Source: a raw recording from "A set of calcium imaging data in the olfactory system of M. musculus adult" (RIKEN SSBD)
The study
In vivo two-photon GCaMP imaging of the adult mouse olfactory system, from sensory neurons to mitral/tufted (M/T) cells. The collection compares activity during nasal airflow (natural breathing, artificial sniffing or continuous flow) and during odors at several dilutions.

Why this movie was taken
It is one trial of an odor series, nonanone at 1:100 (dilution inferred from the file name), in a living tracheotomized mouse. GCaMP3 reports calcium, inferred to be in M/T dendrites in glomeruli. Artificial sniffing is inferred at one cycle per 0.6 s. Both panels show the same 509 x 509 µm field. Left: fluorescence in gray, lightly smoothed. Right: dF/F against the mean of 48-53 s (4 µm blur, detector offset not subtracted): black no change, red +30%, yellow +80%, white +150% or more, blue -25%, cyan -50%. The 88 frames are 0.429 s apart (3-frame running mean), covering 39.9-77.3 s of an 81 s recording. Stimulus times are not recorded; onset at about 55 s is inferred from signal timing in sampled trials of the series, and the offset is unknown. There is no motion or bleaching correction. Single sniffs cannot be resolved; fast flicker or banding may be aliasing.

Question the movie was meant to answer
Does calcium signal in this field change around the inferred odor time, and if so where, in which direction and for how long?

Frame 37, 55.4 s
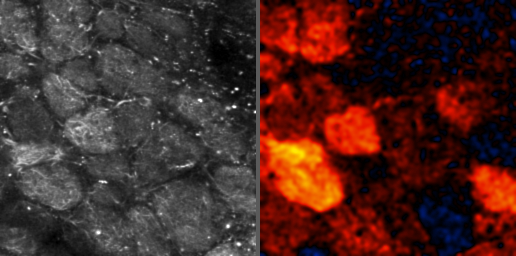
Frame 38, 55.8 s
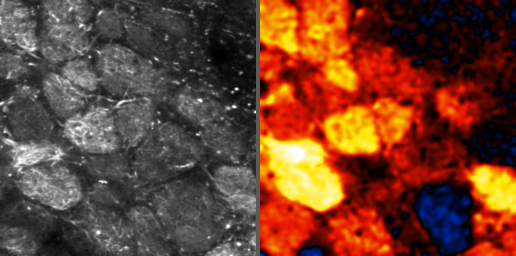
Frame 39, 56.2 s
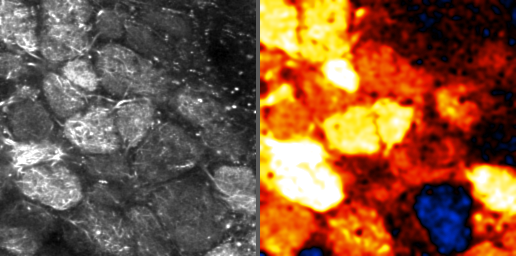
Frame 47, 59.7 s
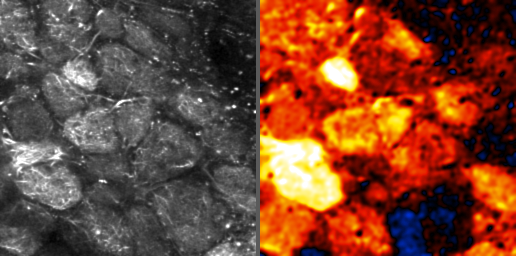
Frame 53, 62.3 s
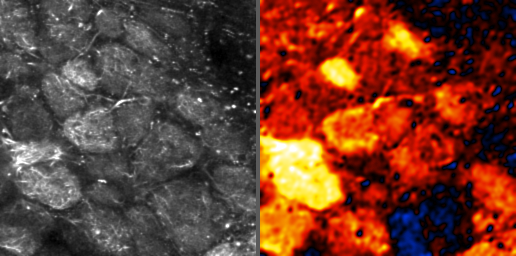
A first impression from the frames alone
Glomeruli that switch on late also tend to switch off late. Seen: the small strong responder and the adjoining glomerulus are missing at 55.4 s and strong at 55.8 s. Both are spared when the oval and bright glomeruli collapse at 67.4-68.3 s. The upper territory lags by seconds at both ends. Another edge glomerulus beside the oval, not followed in the notes, is weak at 55.4 s, clear at 55.8 s, and still clearly raised at 68.3-71.7 s. Scan order is an unlikely cause for the first two: the bright and adjoining glomeruli lie side by side, and early responders lie both above and below the small one. Inference: one property of each input may set both delays. Odor sorption and slow clearance in different parts of the nasal epithelium would do this; high receptor sensitivity alone predicts late offset but early onset. The lags could also come in whole sniffs.

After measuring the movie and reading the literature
Late-starting odor responders also stop late
In three repeats of one odor in one patch of mouse olfactory bulb, a small neighboring group of territories that brightened later than the rest when the odor began also kept more of its signal when the odor ended; why is untested.

The cause could not be tested. It needs sensory-axon imaging, valve and sniff records, other dilutions and a block of inhibition, and none was available. A general rule that all glomeruli's two lags go together came out weak: among 13 ordinary territories it reached p below 0.05 in only 1 of 3 trials, and it can vanish after scan-order correction.

What is seen is narrower. When nonanone arrives, most glomeruli brighten in the frame at 55.4 s. The small strong territory and the one touching the bright glomerulus have almost no signal there in 3 of 3 trials. At odor end they begin falling at 68.7 s, against 67.4 s for the bright and oval glomeruli, again in 3 of 3. By half-level times they lag the bright one by about 0.4 s at onset and 1.1-1.6 s at offset; by first sustained rise, adjoining shows no onset lag in one trial. Three other territories are less clean: the upper one begins falling with the rest in one trial, the strip is not late at onset in one, and purple and the strip were drawn after the late map was seen. The edge glomerulus named by the first reader is not late.

A test without hand-drawn regions, choosing late tiles from one trial's onset and reading the others' offset, agrees: late tiles keep a median 0.93-0.98 of their signal at 68.3 s, early ones 0.18-0.20. Exceptions exist: 1-19 late tiles per trial lose over half, and a top-left corner patch is late in two trials but falls early. Most late tiles form one patch, so truly independent cases number about two or three, from one odor, dilution and field.

The running mean blurs both ends alike, and undoing it keeps the late start. Movement is small, clipping cannot produce it, and scan order is unlikely since the bright and adjoining glomeruli lie side by side.

A pure arrival delay predicts equal lags, which two of two measured territories contradict. Signal rises at odor end in purple, the strip and a suppressed glomerulus, 3 of 3 trials each, which suggests release from inhibition; the other three late territories show no consistent rise. I infer slower input plus inhibition, about 40%.

The nearest opened paper maps glomeruli with diverse onset, persistent and slow-rising signal. New here is only their pairing in a few territories. Spors 2006 and the source could not be read.

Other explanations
Inhibition gating alone, about 20%. For: rises at odor end in 2 of 5 late territories and in the suppressed glomerulus. Against: 3 of 5 late territories only persist.
Sorption and slow clearance alone (the first reader's idea), about 20%. For: slow rise of the upper territory; wash-out could lengthen the offset lag. Against: equal pure delays are excluded for 2 of 2 territories and clearance alone does not predict rises; Coppola 2019 found no match of sorption and response maps.
Whole sniffs or sniff phase, about 10%. A 0.4 s lag fits within one inferred 0.6 s sniff, 1.1-1.6 s about two. Untestable at 0.43 s per frame without a sniff trace.
One local cluster or shared neuropil counted several times, about 7%. For: clustering and the 55-tile patch. Against: adjoining (18 tiles) is a separate patch that gives the same result.
Scan order, running mean, movement or display, about 3% for the late class. Against: bright and adjoining lie side by side; sign holds within most row bands. Scan order could produce the weak trend among ordinary territories.
High affinity alone, under 5%: predicts early onset.

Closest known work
Nearest opened: PMC6397951 (passages): glomerulus-specific onset latency in juxtaglomerular cells, and maps of quickly declining, persistent and slow-rising glomeruli. Same: timing differs by glomerulus at both ends. Left as new: the same few territories being late at both ends in repeats of a long odor, and offset lag exceeding onset lag in two.
PMC8059884 (passages): glutamate onto M/T dendrites has variable latency and duration, slow rises and prolonged signal after odor. Differs: no on-off pairing in passages read.
PMC8578712 (passages): distinct slow patterns of that input persist after glutamate-receptor block, favoring an input origin.
PMC6597857 (passages): single artificial inhalations, timing by cell type.
PMC3578271 (passages): OFF cells and rebound after inhibition in juxtaglomerular neurons; the rises here are of that kind.
PMC6397952 (passages): M/T cells signaling concentration decreases.
PMC6768483 (passages): slower lateral bulb, sorption discussed.
PMC6826284 (passages): doubts chromatographic maps.
Spors 2006, PMC6674558: not available; the likeliest prior report.

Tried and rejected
Edge glomerulus as a late member: rejected. A general on-off law among ordinary territories: not supported per trial in 2 of 3 and scan-dependent. The 1/8568 chance: withdrawn, because two ROIs were chosen with sight of the after-odor map and territories are clustered. Tile p values: not used, tiles are not independent. Off half-times for upper, purple and strip: unstable. Equal-delay model: rejected for small strong and adjoining. Olive: slow half-rise but falls with the early set; it stays in the 13.

